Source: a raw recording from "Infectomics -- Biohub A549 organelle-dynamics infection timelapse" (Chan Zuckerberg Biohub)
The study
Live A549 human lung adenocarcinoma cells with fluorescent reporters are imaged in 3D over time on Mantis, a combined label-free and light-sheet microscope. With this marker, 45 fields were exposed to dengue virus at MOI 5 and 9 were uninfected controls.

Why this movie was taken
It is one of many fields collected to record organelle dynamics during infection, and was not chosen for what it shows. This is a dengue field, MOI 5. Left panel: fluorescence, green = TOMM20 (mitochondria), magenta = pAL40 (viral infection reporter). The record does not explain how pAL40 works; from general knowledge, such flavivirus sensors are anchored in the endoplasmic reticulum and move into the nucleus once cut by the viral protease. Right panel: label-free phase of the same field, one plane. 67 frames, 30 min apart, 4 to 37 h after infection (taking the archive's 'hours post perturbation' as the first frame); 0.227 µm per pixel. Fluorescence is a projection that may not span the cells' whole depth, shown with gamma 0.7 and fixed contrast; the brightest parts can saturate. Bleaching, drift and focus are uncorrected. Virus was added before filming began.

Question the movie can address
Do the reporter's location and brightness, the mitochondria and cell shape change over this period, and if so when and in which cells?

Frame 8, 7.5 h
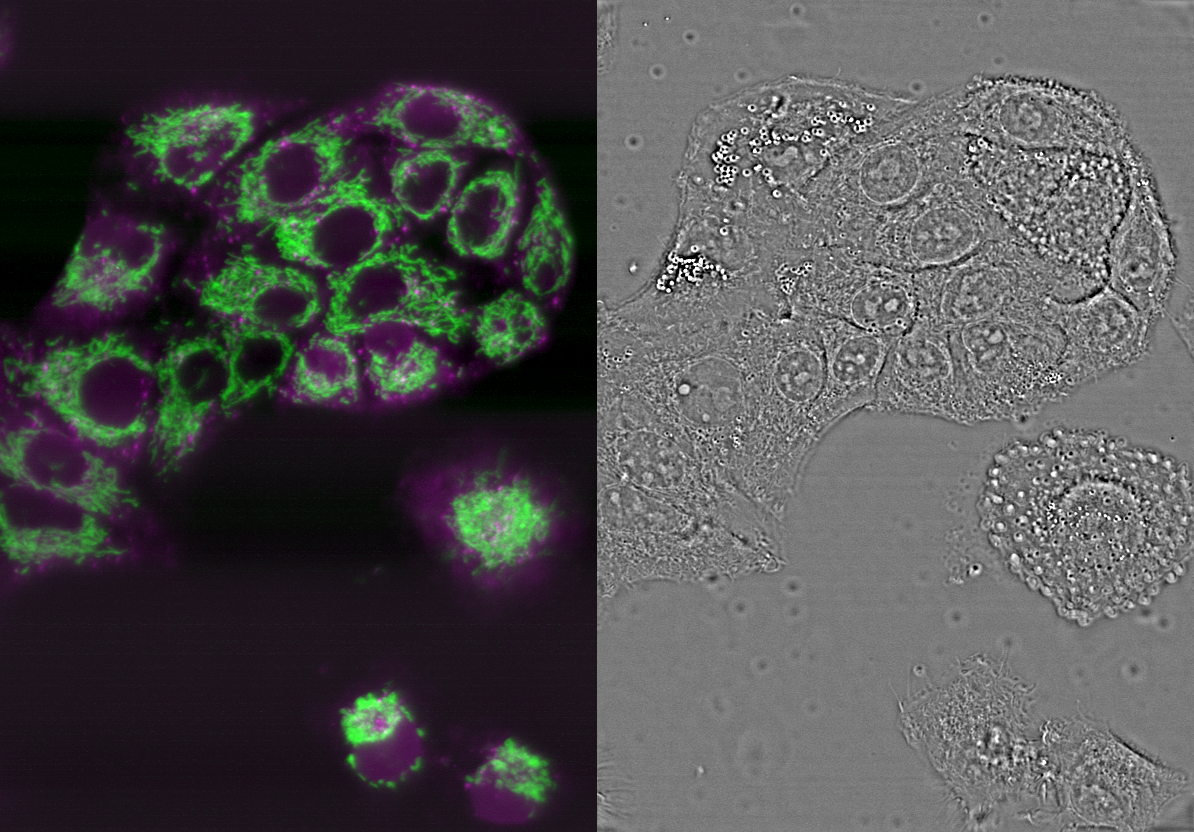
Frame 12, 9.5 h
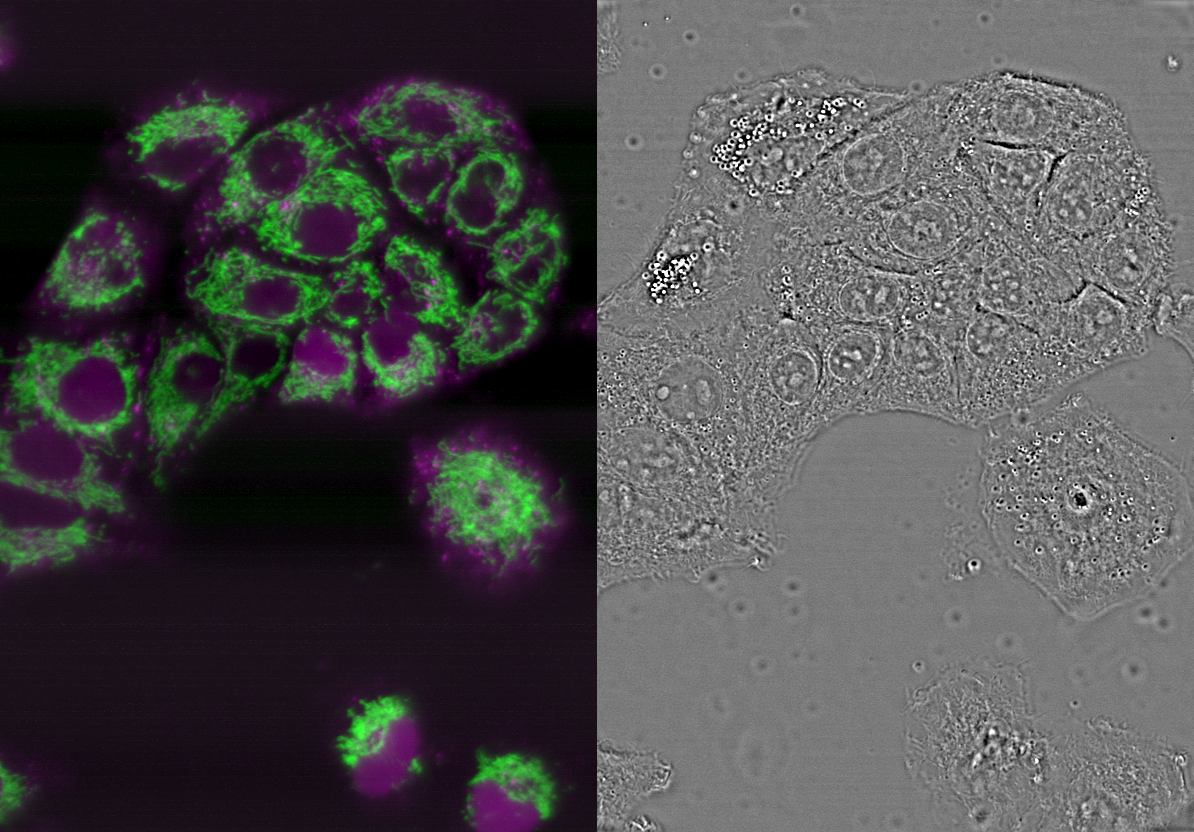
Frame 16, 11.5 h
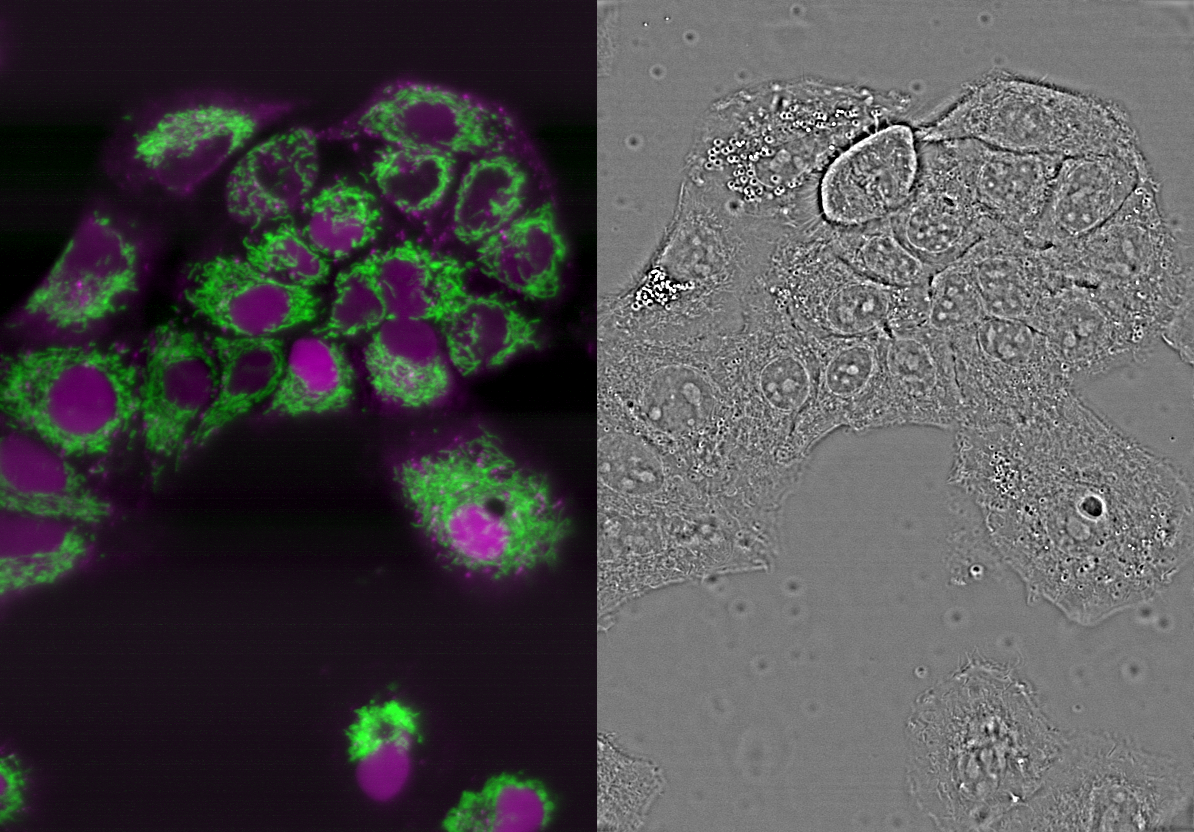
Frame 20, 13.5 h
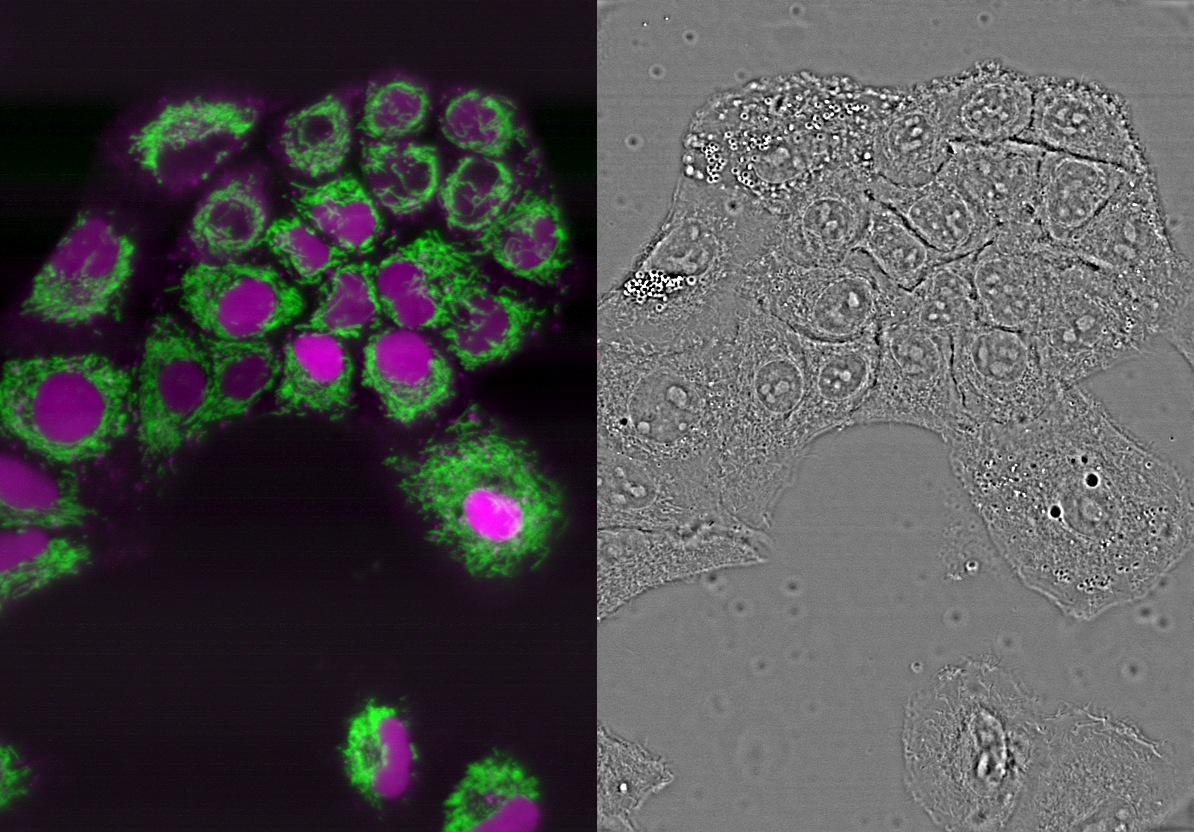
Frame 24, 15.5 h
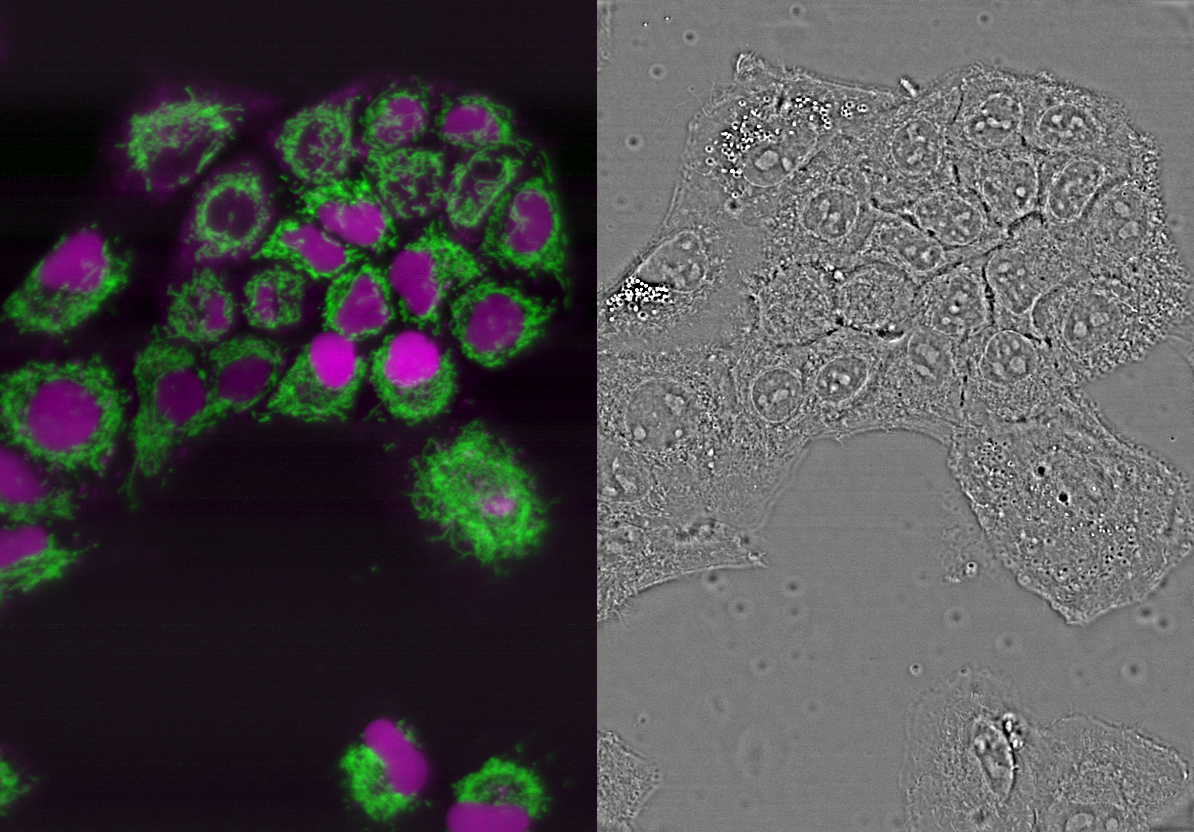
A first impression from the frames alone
Sisters share the same all-or-none reporter fate, and dark fate runs in whole pairs. Seen: both daughters of the large interior cell that divided at 7.0 h, and both of the 12.0 h division, keep dark nuclei to the end, while every other pair I can follow ends with two positive nuclei. No pair is split into one dark and one positive. Known: at a true MOI of 5, random uptake should leave under 1% of cells uninfected, so several lasting dark cells are unexpected, although effective MOI can be far lower. Inference: permissiveness, or infection itself, is set before division and inherited (receptor level, interferon state, or a non-expressing reporter subclone). The notes describe uneven infection but not its lineage structure.

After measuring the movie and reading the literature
Sister cells usually share dengue reporter outcome
In one dengue-infected field, all six pairs of sister cells that could be tested ended alike, both lit or both dark, which is most simply explained by both inheriting whatever infection the mother already had, although some sisters lit up hours apart.

The test that would tie sister agreement to lineage came out inconclusive, so that comes first. In the main field all six informative sister pairs end alike, two dark and four bright, but pairing only near neighbours reproduces this in 7 of 57 ways (12%), and adjacent non-sisters agree in 19 of 31 cases. Dark cells cluster, and one field cannot separate family from place.

A dengue protease sensor of this type should leave the cytoplasm and fill the nucleus once the virus is translating. I followed the island frame by frame and measured nuclear/surround reporter. At 25.5 h dark sisters read 0.75-1.19 and bright sisters 5.3-14.4; the dark ones are below 1 at 37 h. The first reader's 15.5 h pair came from a mother already positive, so its agreement is trivial. A fifth dark cell never divides. The dark cells do express the sensor, which stays in their cytoplasm, as in controls.

Other wells show both support and limits. Dark sister pairs recur in A3, B2 and B3: over four movies 6 of 7 stay dark to the end. The seventh, in B2, is dark until about 27 h and then gains signal, strongly in one line (8.8 at 37 h) and weakly in the other (2.1). In A4, two sisters born at about 5 h differ sharply at 12.5 h (4.0 against 0.58), the second turning on some 7 h later. A presumed A3 pair differs by about 4 h, and one main-movie pair also lags (8.8 against 1.7 at 12.5 h). Sisters are therefore not all-or-none in time. These pairs were picked by eye and give no frequency.

The simplest reading is ordinary. Virus was added before filming, the sensor reports only from about 10 h, and these cells divided meanwhile. A mother already infected, or missed, gives both daughters her status. Three dark founders of 14 suggest an effective multiplicity near 1.5, a rough inference. Whether mothers were infected at mitosis was not seen. Heritable resistance stays possible, above all in a B2 clone that divides again and stays dark, but an uninfected founder predicts the same.

The projection can overlay nuclei and disturbed a few seeds; it cannot create the fivefold gap. 

The archive has no paper. The nearest paper opened, PMC6299096, shows sister agreement beyond proximity in drug-treated cells; PMC9640912 shows dengue reporter timing without sister data in the passages read. What is left is a new case, with staggered onset the better lead. Lineage tracking in all 45 fields with a neighbour control, plus viral RNA staining, would decide.

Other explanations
(a) Heritable refractoriness (receptor or interferon state), about 15% as main cause. For: a B2 lineage whose two dark sisters divide again at about 26.5 and 31.5-32 h among positive neighbours, descendants dark to the end (three of four measured at 37 h, N/C 0.66-1.07). Against: an uninfected founder predicts the same, and the film ends about when a second round would become visible; another B2 dark pair does gain signal. Untested: interferon or receptor state.
(b) Spatial clustering only (patchy exposure, crowding, local interferon), about 15% as the whole cause. For: 12% local null; dark cells sit together on the upper side. Against: a positive pair lies between and beside the dark pairs. 
(c) Non-expressing subclone: rejected for the five dark cells here. 
(d) Artefact. Red saturation is at most 0.24% of pixels and N/C is a ratio within one frame, so bleaching, gamma and display scale cannot make a dark nucleus. The projection can superpose neighbouring nuclei, and did disturb some seeds (early lower pair, late right-hand dark sister); it could inflate a positive but not hide one next to bright siblings. Averaging or excerpting is not involved: every frame was kept and all were viewed for the main movie's divisions.

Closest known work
Nearest opened: PMC6299096 (passages). Same: sister fates agree and a distance control is applied. Differs: cisplatin in a colon cancer line, not virus; there unrelated cells at similar distances do not agree, whereas my distance control was inconclusive. 
PMC9640912 (opened, passages). Same: dengue protease reporter moving to the nucleus, per-cell timing, absent in mock. Differs: no sister or lineage result in the passages returned for 'daughter', 'division', 'sister'. 
PMC9910831 (not opened, abstract): transiently heritable interferon fates in fibroblasts; bears on rival (a). 
PMC4697819 (not opened): phage P22 episome goes to one daughter only; a contrast case. 
PMC11347022 (not opened): MOI affects start time and variability in vaccinia; bears on staggered onset. 
LEFT AS NEW: only the case itself, sister agreement and staggered onset with a dengue reporter in A549 cells. Eight searches of titles and abstracts found no such report, which is weak evidence of absence.

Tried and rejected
Counting all pairs as evidence: rejected, since the mothers of the 15.5, 22.5 and 28.5 h divisions were already positive. Random pairing as the only null (3%): rejected as too generous beside the local null (12%). Fixed-intensity onset times: rejected, because cytoplasmic reporter over the nucleus crosses the threshold in three dark sisters; N/C used instead. Non-expresser and display artefact: rejected. 
Needed and not run: pooled sister-versus-neighbour concordance over all 45 fields (only five dengue movies available, no full sister table built); viral RNA or NS3 staining and interferon state (not in the data). 
Limits: seeds were placed by hand and interpolated, timings good to about 1 h; split pairs were chosen because they looked split, so they give no frequency; in a check only one sister each was measured for the A3 and B3 pairs, and those seeds were not checked by overlay. Automatic bright-nucleus counts rise from 0-6 to 12-34 in dengue fields and stay at 0-2 in the control.

